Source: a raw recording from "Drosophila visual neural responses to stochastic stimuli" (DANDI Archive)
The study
The authors image motion-detection neurons in the optic lobe of living fruit flies by two-photon microscopy during visual stimulation. They alter ion channel expression in single cell types to ask how input timing relates to the speed tuning of the direction-selective cells T4 (light edges) and T5 (dark edges). Mi1 is an excitatory input to T4.

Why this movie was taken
It is one recording of many. By its label it is a genetic control, a female with the Mi1 driver and no manipulation. T4 and T5 express GCaMP6f, brighter when calcium rises. Left: fluorescence, fixed contrast. Right: dF/F against each pixel's 25th percentile in this clip, from -100% (black) to +522% (white), so no change is dark grey. The clip covers 0 to 59.69 s of a longer session, 4 raw frames averaged per frame; times assume 13 Hz (the series header says 3 Hz). Scale is not recorded. The session included sine-wave gratings, but what was shown here, and when, is not stored. Frames appear already motion-corrected; many were shifted back, leaving black margins and jumps that also affect the right panel. Stripes or uniform flicker are probably stray stimulus light. No individual cells or layers are labelled.

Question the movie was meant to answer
How does calcium in T4 and T5 behave over time in a control fly during a visual stimulation session?

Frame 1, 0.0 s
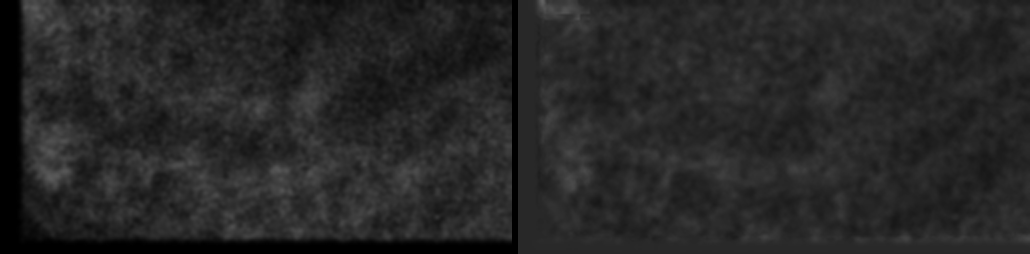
T4 and T5 are the first strongly direction-selective neurons in the fly's motion pathway. From other work, T4 dendrites in the medulla compare inputs from neighbouring points in visual space, with Mi1 supplying fast excitation for light edges, while T5 dendrites do the same for dark edges in the lobula. Both send axons to the lobula plate, where four layers each collect cells tuned to one of four directions. Speed tuning should depend on the relative timing of these inputs, which the ion channel manipulations are meant to shift. This control keeps the native channels, so it shows the unaltered response. GCaMP6f follows the calcium that enters as the cells depolarize, with a decay of some hundreds of milliseconds.

At the start, the population is close to its quiet level: dF/F is nearly uniform and near zero, with only slight elevations in a few patches. The dim, mottled fluorescence probably comes from densely packed fine processes, perhaps lobula plate terminals, since no separate cell bodies or axons can be made out. The brighter patches may hold more labelled processes or more resting calcium; one frame cannot separate these. It also cannot say whether a stimulus is on, because a grey screen or a poorly matched direction would both leave these cells quiet.

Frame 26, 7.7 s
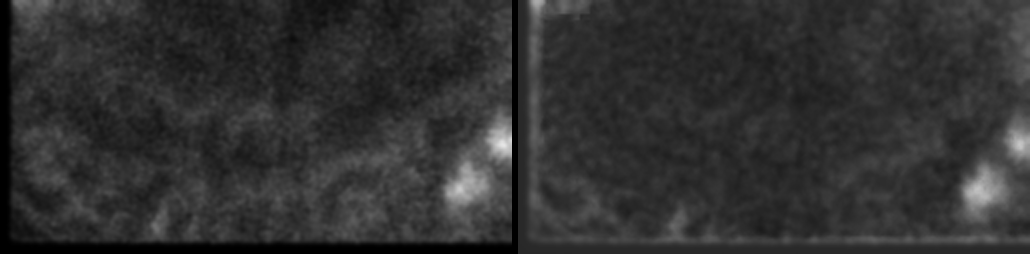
A small group of T4/T5 processes has just gone through a strong calcium rise while most of the population stayed quiet. Two compact, neighbouring clusters at the edge of the imaged area sat at baseline at 6.8 s, reach roughly 300-400% dF/F by 7.4 s and are about as high at 7.7 s. Earlier, a curved strip of neuropil elsewhere brightened more weakly, to about 120% at 2.2-2.5 s, was back near baseline by 3.7 s and rose slightly again at 4.0-4.6 s. Both weak rises come as the tissue shifts a little and much of the field brightens, so a change of focus could explain them as well as a brief depolarization.

From other work, T4 and T5 terminals are retinotopic, so neighbouring processes report neighbouring points in space. A full-field grating in a preferred direction should light up much of a layer, so such confined activity suggests a local moving feature, or spontaneous input to a few columns. For the two clusters, tissue slipping through the focal plane is less likely, because the surrounding tissue shows no comparable change. Without stimulus timing, direction selectivity cannot be judged.

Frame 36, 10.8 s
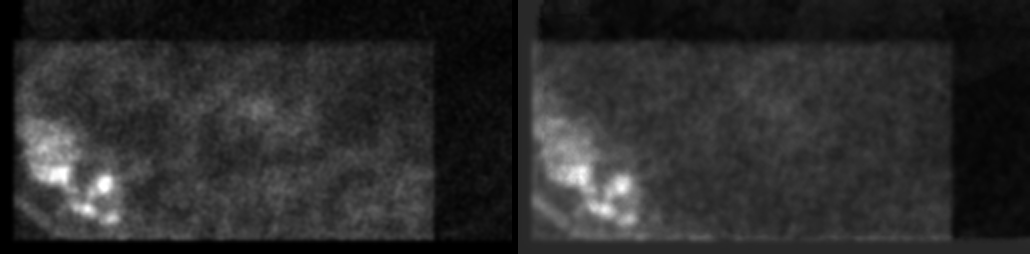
Separate groups of T4/T5 processes now fire one after another across the neuropil. The two edge clusters fade from 7.7 s and have lost about three-quarters of their rise by 9.2 s, as expected when the input stops and GCaMP6f decays. As they fade, a central cluster and a smaller patch beside it rise sharply by 9.2 s, peak at about 9.5 s and are almost gone by 10.8 s. A third group, at the opposite edge, begins to rise at 10.5 s and is strongly active at 10.8 s.

This order, with similar spacing and steps of roughly 1.5 s, favours a local feature crossing a retinotopic map over full-field drive, which should recruit many columns together. Three of four other control flies are also active at about 8-10 s of their sessions, which supports visual drive. The quiet tissue between clusters is less expected from a continuous sweep, so separate local stimuli or spontaneous bursts remain possible. The third response was under way before the large registration shift at 10.8 s, so tissue motion did not start it, although it could exaggerate its strength.

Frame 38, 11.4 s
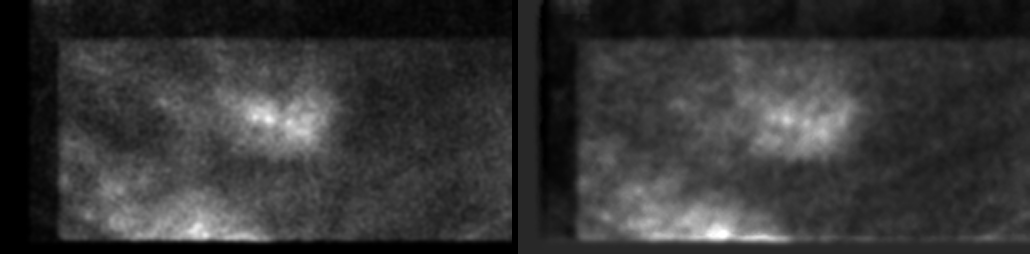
T4/T5 activity now travels along the edge of the neuropil, recruiting neighbouring groups in turn. The outer clump that lit up at 10.8 s is already falling at 11.1 s as new beads, beside round dark profiles, peak farther along the same margin, and by 11.4 s the lead has moved on again as a more diffuse glow. Registration jumps between these frames and fine structure is lost at 11.4 s, so tissue also moved through the focal plane, probably as the fly moved. Even so, the front advances by a similar distance in each 0.3 s step, which a focal jump alone would not give.

A moving edge crossing a retinotopic map would produce this. Four other control flies show a wave running the same way at the same point in the session, so a shared visual stimulus is a better explanation than spontaneous spread. The central processes, near 60% at 10.8 s, rise again to about 270% by 11.4 s where they were active at 9.2-9.8 s. They do so as the edge wave approaches the same position along the neuropil, so the edge may be driving both groups, perhaps in different layers of the map.

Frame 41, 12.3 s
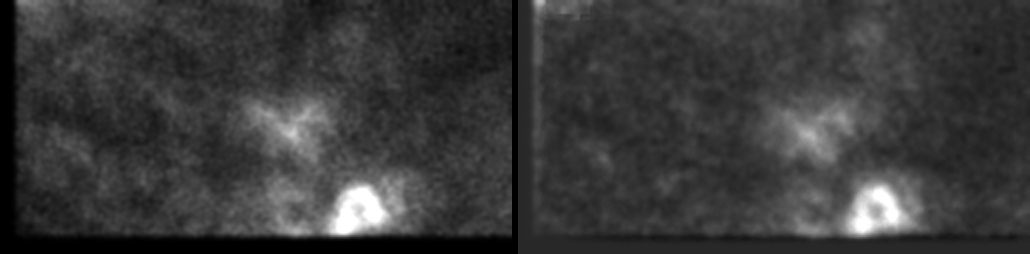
The edge wave of T4/T5 activity passes the central processes, which complete a response lasting roughly a second. Their calcium climbs from 11.4 s, is highest at 11.7-12.0 s, at about 370% dF/F, and falls by nearly half by 12.3 s. That peak comes as the wave passes the same position along the neuropil, as expected if one moving edge drives both groups. The cluster stays in one place through a large registration jump, which favours real depolarization over a mere return of the earlier focal plane. Its beads merge into a branched shape, so some movement in depth remains likely.

At the nearby edge, the front lies in a small bright group at 11.7 s, a curved strand at 12.0 s and a ring around a dark centre, above 500%, at 12.3 s, each farther along the margin. GCaMP6f is usually kept out of the nucleus, so the ring could be a cell body, or labelled terminals around an unlabelled process or trachea. Its outline sharpens within one frame, so a change of focus may contribute, but its place in the sequence and the fairly steady registration from 12.0 s make strong firing the simpler reading.

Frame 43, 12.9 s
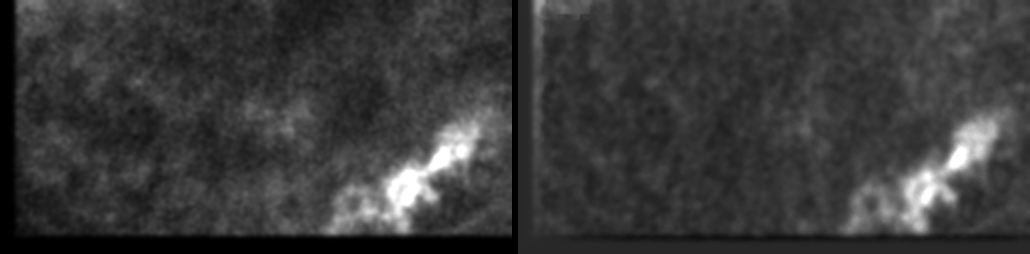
The edge wave now passes up a strip of T4/T5 processes, with adjacent groups peaking in turn, as expected if a moving edge or grating bar crosses neighbouring columns of a retinotopic map. The ring is strongest at 12.3 s, the group beside it by 12.6 s, and a third farther along by 12.9 s. The ring loses about a quarter of its signal between 12.6 and 12.9 s but keeps its place and dark centre, so its calcium is probably decaying there after its input stopped.

Registration is steady and the surrounding mottling largely unchanged, so the ring and its neighbours are probably truly active, though a slow tilt through focus could contribute. With the earlier steps, the wave has crossed the imaged neuropil in about 2.5 s. Four other control flies show a wave in this direction at this time, so a shared stimulus is much more likely than spontaneous spread. The narrow strip could be one direction-tuned lobula plate layer, with the tissue beside it tuned otherwise, but no layer is marked. Meanwhile the central processes return almost to baseline, completing the decline seen earlier.

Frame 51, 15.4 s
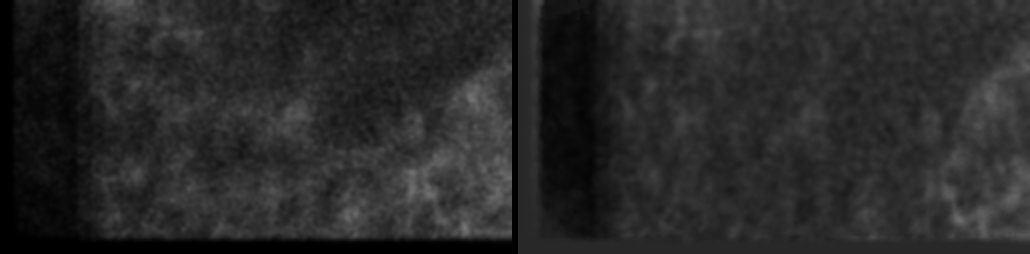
The active strip of T4/T5 processes returns towards rest with no comparably strong response following it. Its calcium falls steeply from 12.9 to 13.2 s, then more slowly until little remains at 15.1 s. Some of the first drop is probably smear, because fine structure blurs across the whole field at 13.2 s and sharpens again by 13.5 s. The slower tail fits GCaMP6f decay and calcium clearance after input stops. The ring, active first, has mostly faded by 13.8 s, while the last-recruited group is still clearly raised. Decay in the order of activation supports sequential drive along the strip, although the sweep either stopped or left the imaged area.

Far from the strip, one small spot, perhaps a single terminal, brightens from 13.2 s, peaks at 13.5 s and fades by 15.1 s. It sharpens as the registration shifts, so focus may contribute to its onset, while its gradual fade over the next frames looks more like calcium. Activity this confined could be spontaneous. The faint outline beside the strip at 15.4 s follows a registration shift, so it is weak evidence of new firing.

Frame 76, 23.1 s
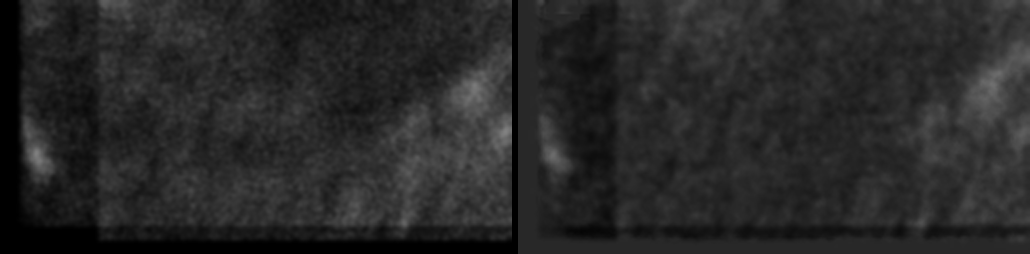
T4/T5 processes go through a new round of activity, a near-quiet moment, then a second, smaller response. A beaded strand near one edge of the neuropil is raised from 16.3 s, strongest at about 17 s and again at about 18.8 s. It lies mostly outside the imaged area at 17.8 s, so this could be one sustained response or two. Its onset coincides with a registration shift, but it fades from 18.8 to 20.3 s with registration nearly steady, as calcium would. The central processes are modestly raised over the same period, and the strip on the opposite side is strongest at 17.8 s and weaker by 19.1 s. This overlap suggests broader drive than the earlier one-by-one sequence, as a grating might give.

As these decline, one small group at the strand's margin fires strongly and alone, reaching nearly 400% dF/F at 20.0 s and fading by 20.6 s, when the rest is near baseline. The strip is active again from 21.2 s, peaks at 22.2 s and is declining by 23.1 s. Two strip peaks about 4 s apart do not establish a rhythm. An edge spot at 23.1 s, in the incompletely sampled margin, may be a local response.

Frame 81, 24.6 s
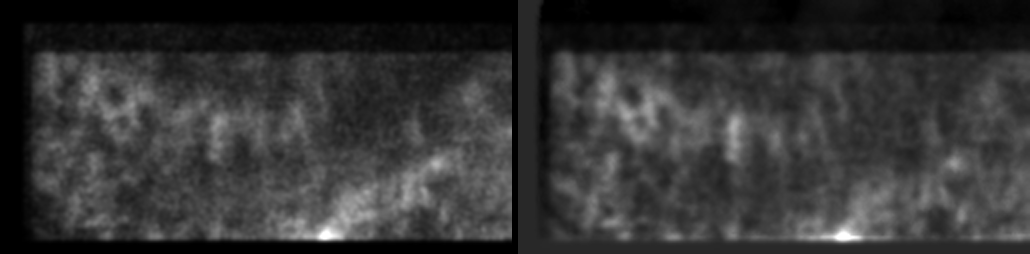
A second wave of T4/T5 activity runs along the edge of the neuropil, on the path and in the direction of the one at 10.5-12.9 s. The edge spot at 23.1 s grows by 23.4 s into a continuous curved strand at the same margin. That strand then fades as the lead moves along the margin at 23.7-24.3 s, and by 24.6 s the processes at the foot of the opposite strip are lighting up, as expected when a moving edge leaves the first columns and reaches later ones. Processes around a dark centre rise at 23.7 s and the central cluster at 24.0 s, roughly as the front passes their position, much as the central cluster did in the earlier wave. By 24.6 s a fine mesh of raised calcium also spreads over much of the neuropil.

This wave comes about 12 s after the first, is weaker, and appears in four other control flies at the same time and in the same direction, which points to a repeated visual stimulus. It could be the same edge again, or an edge of opposite contrast that favours T4 over T5 or the reverse. Registration jumps repeatedly, so changing focus probably adds to the mesh and hides part of the front, and the straight border at 24.0 s comes from averaging misaligned frames.

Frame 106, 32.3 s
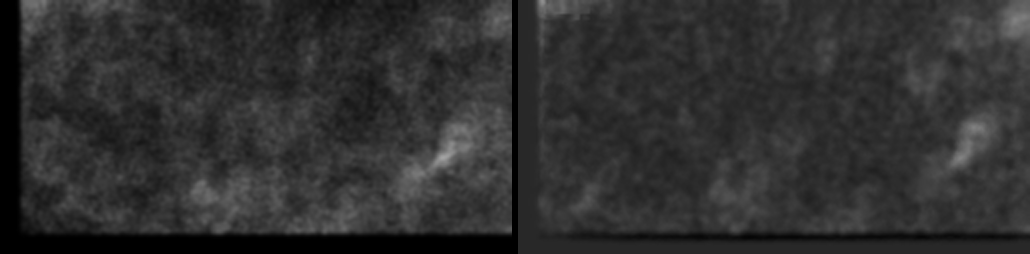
T4/T5 processes finish the second wave, then go through a slower round of broader activity before returning close to rest. The wave reaches the opposite strip, which fires strongly at 24.9-25.2 s, at roughly 300% dF/F, with the peak moving up it before it fades to a glow by 25.8 s. At 26.8-27.4 s processes around a dark centre become active, probably the same group as at 23.7 s, with small clusters at the margin. From 28.3 s the ring becomes an elongated patch, a bright spot fires at the edge and another appears in the strip region. Calcium is raised over much of the neuropil by 29.2 s and has fallen almost everywhere by 31.1 s.

This broad rise builds over about a second with registration fairly steady, so real depolarization is likely, although the sharp mesh at 29.8 s coincides with a shift and may be a different focal plane. Two of four other control flies show almost nothing at this time, so it may reflect spontaneous input, arousal, or a stimulus that only some recordings sample. At 32.0-32.3 s a short strand in the strip is active while the surrounding neuropil stays quiet, which is fair evidence of local firing.

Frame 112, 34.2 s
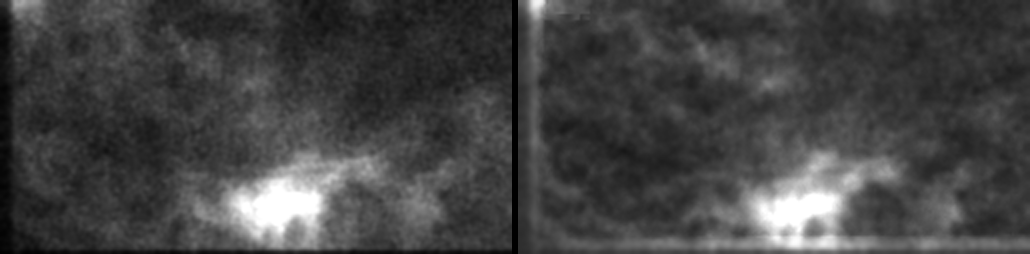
T4/T5 processes at the edge of the neuropil go through a strong calcium rise that travels along a curved path, recruiting neighbouring groups within about a second. Diffuse activity appears on the strip side at 32.9-33.2 s. By 33.5 s it has sharpened into an arch around a dark centre, strongest at the crown and the limb on that side. The peak passes to the opposite limb at 33.8 s and just beyond it by 34.2 s, where dF/F reaches the display ceiling, while the first limb fades.

Registration is fairly steady from 33.2 s and the dark centre keeps its place, so sequential firing is likely. The wave runs opposite to those at 10.5-12.9 s and 23.4-25.2 s, as expected if an edge now crosses visual space the other way. Four other control flies reverse direction at the same time, so a shared stimulus is a better explanation than spontaneous spread. The arch's change into a broad clump suggests some focal drift as well.

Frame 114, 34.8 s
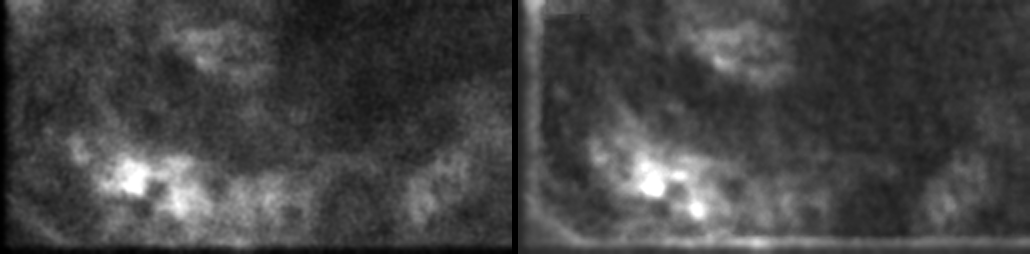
The wave of T4/T5 activity continues along the edge of the neuropil in the same direction, recruiting two more neighbouring groups. The group that was brightest at 34.2 s breaks into weaker beads by 34.5 s as the next one peaks, and by 34.8 s the lead has passed farther on. A small dark gap between the last two groups stays put while activity passes from one side to the other, so this is better explained by sequential firing than by one bright structure sliding. The fall behind the front, mostly within 0.6 s, suggests brief drive to each column followed by GCaMP6f decay.

A fairly steady advance over more than a second, matched in time and direction in other control flies, makes a moving edge crossing a retinotopic map the likely cause. Over much of its course this wave runs slightly deeper in the neuropil than the two that went the other way, which would fit neighbouring lobula plate layers tuned to opposite directions [PMC8769539], although shifting registration blurs the comparison. A separate group deeper still rises at 34.5 s and is already weaker at 34.8 s. It could be columns of another layer seeing the same edge, but its changing texture leaves some focal shift possible.

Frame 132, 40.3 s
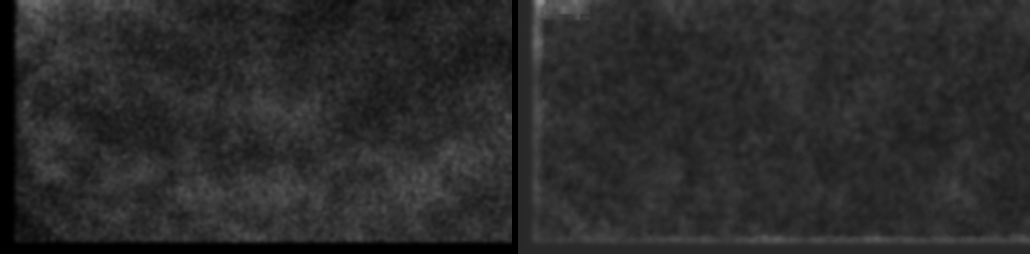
The travelling wave of T4/T5 activity runs out at the far margin, and the population returns almost to rest after a slower response confined to the strip on the opposite side. The lead moves on from the 34.8 s group at 35.1 s, and a patch at the margin peaks at about 35.4 s, as expected if the wave reached the edge of the imaged area. The wave's brightest groups and the deeper group are near baseline by 35.7 s. Registration jumps at 35.1 s but is steady afterwards, so the handover to the margin and most of this decay are probably real, although raised signal along that border is less reliable.

The strip's processes, modestly raised at 34.8 s, form a long active band at 36.6 s, a thin beaded strand at 37.5 s and one small spot at 38.5 s, then fade by 40.3 s. This outlasts a single calcium decay, so some processes were probably driven longer or again, though focal drift could also narrow the band. Weak central patches at 38.5 s fade within a second. The final quiet fits either a stimulus gap or an ineffective direction.

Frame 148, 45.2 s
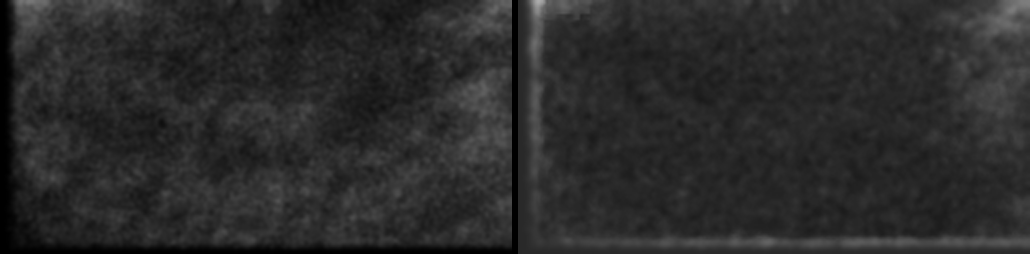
T4/T5 processes stay close to rest for about four seconds, then a new, diffuse calcium rise begins on one side of the neuropil at 45.2 s. The quiet is broken only by a small group at the opposite margin, beside a dark centre. It is faintly raised at 41.8 s, strongest at 42.5 s, at only about 90% dF/F, and almost gone by 44.3 s. This response is far weaker than the earlier waves, and with stray-light striping and shifting registration it is only modest evidence of firing.

Most columns were therefore probably receiving little effective motion drive, as expected during a stimulus gap or an ineffective direction.

The new rise is absent at 44.3 s and reaches roughly 100-200% dF/F by 45.2 s, fast enough for renewed depolarization. Its lack of beads or strands suggests many fine processes, or active ones slightly out of focus. A small registration shift accompanies it, so one frame cannot exclude tissue moving into the plane.

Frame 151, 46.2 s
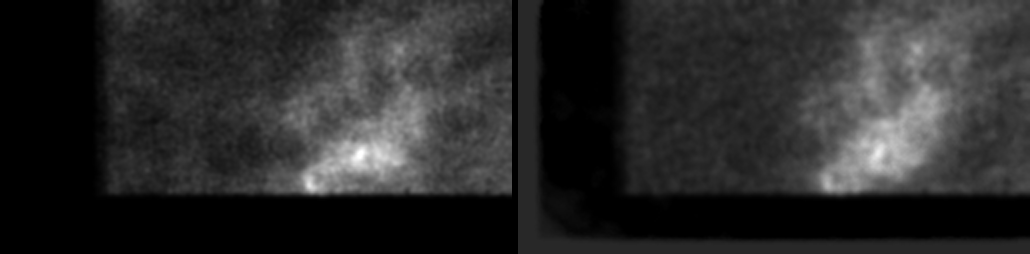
The diffuse rise at 45.2 s develops into a strong calcium response that T4/T5 processes pass inward from that side and along an oblique band within about a second. Two neighbouring groups are active at 45.5 s. By 45.8 s the peak, at roughly 400-450% dF/F, lies farther along, and a small clump leads it. That clump keeps its place and is strongest at 46.2 s, when a new group lights up beyond it and the first-recruited groups have faded to a glow. Registration jumps at 45.5 s but then changes little, so sequential recruitment is likely, and the glow at 45.2 s was probably its true start.

A moving edge crossing a retinotopic map would fit. The wave runs in the direction of the one at 33.2-35.4 s, about 12 s later, and four other control flies show it at the same time and in the same direction, so a shared stimulus is much more likely than spontaneous spread. Beside the band, a small spot at 45.8 s gives way to wider, weaker activity, perhaps from neighbouring columns. A ring around a dark centre loses its outline by 46.2 s, so focal drift probably adds to the decay there.

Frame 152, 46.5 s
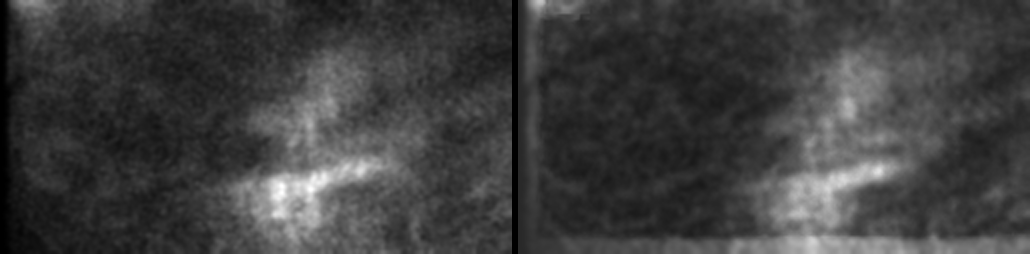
The T4/T5 response is still strong 0.3 s later, and its peak lies farther along the oblique band. The bright clump of 46.2 s is replaced by a thin beaded strand joined to a broader patch near or just beyond the clump that was leading, while the broad glow behind the strand falls towards baseline. This fits a moving edge reaching the next columns as GCaMP6f decays in those already passed.

The size of the step is uncertain. Registration jumps by a large amount, bringing into view tissue beyond the patch that lay outside the imaged area at 46.2 s, so some of its activity may have begun earlier. The sharp change from clump to strand also suggests a new focal plane, probably through fly movement. The weaker activity beside the band persists with altered texture, so not all of the response has moved on. The raised dF/F along the newly sampled border, and the corner spot, are unreliable as firing.

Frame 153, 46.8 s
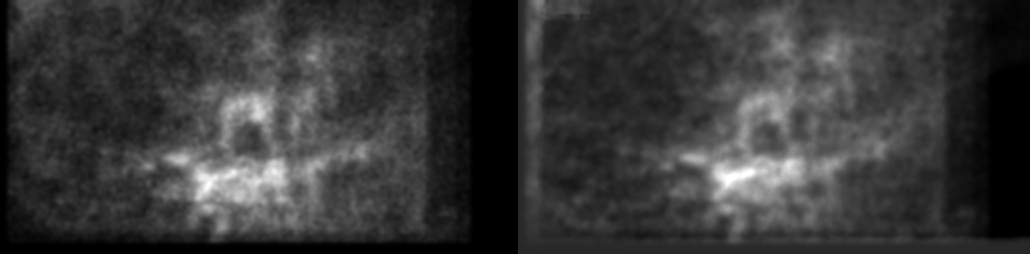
T4/T5 processes farther along the band are now strongly active, while those that led 0.3 s earlier decline. The strand seen at 46.5 s dims but keeps roughly its position, so the new peak is unlikely to be the old one displaced by misalignment. That peak, near the display ceiling, lies just ahead of the earlier patch, with a small separate group raised beyond it. Both sites were already imaged at 46.5 s and close to baseline, so their rise is new. It fits a moving edge reaching successive columns at a fairly steady pace, with GCaMP6f still decaying behind it.

Beside the band, processes outlining a dark centre also appear at about the position the front has reached, so they may be columns of another layer seeing the same edge. Because registration jumps again and fine texture changes across the neuropil, this outline may partly be a different focal plane coming into view, and the size of the rise along the band is uncertain for the same reason.

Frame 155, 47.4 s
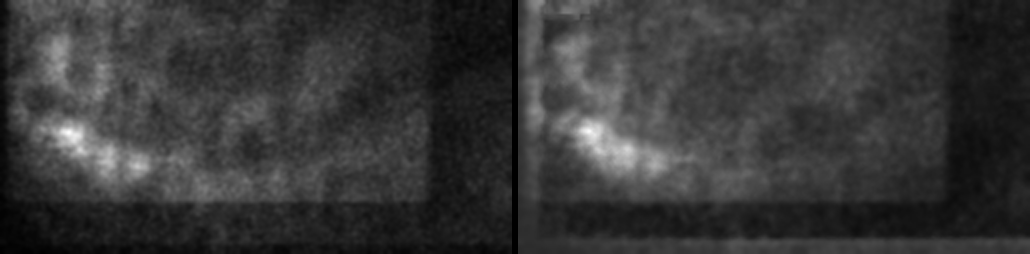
T4/T5 processes pass the response on toward the margin opposite the side where it apparently began. The leading groups become the new peaks. The small group ahead at 46.8 s lies within the strongest activity at 47.1 s, and an even smaller clump beyond it lies beside the peak at 47.4 s, when active groups form a beaded chain. The former peak drops to a faint glow. A moving edge crossing a retinotopic map in a little over two seconds would explain this order, and the matching wave in other control flies makes that more likely than spontaneous spread.

The dark centre beside the band keeps its place while its surrounding processes fade, so misalignment alone cannot produce the advance, and those processes were probably active at 46.8 s. The near-ceiling patch falls very quickly for GCaMP6f, however, so altered focus or smear probably exaggerates its decay. At the margin just beyond the chain, another weak outline around a dark space appears at 47.4 s, perhaps the next columns being recruited.

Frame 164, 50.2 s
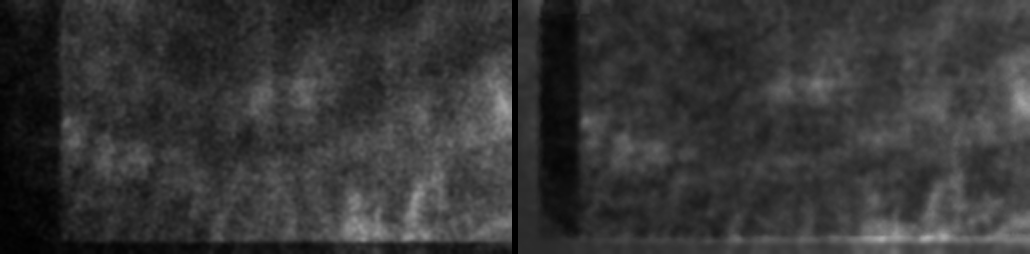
The T4/T5 wave reaches the far margin and dies away, while weaker activity appears on the side where it apparently began. As calcium in the beaded chain drops after 47.4 s, a neighbouring group beyond it at the margin peaks at 47.7 s and fades by 48.3 s, so the wave probably ran on to the edge of the imaged area. The chain then stays moderately raised in the same place, at about 200% dF/F, until about 48.9 s before fading to a faint trace by 49.8 s. GCaMP6f decay alone should not stall like this, so some processes probably received continued or renewed input, although sharper focus at 48.6 s could also help.

On the other side, upright strands near the margin rise from 48.9 s and keep their place through 50.2 s, joined by an edge patch and two weak central patches. This could be a further local response to the stimulus, but the strands border unreliable margin, and gradual texture change suggests focal drift. Most of the neuropil is only slightly raised.

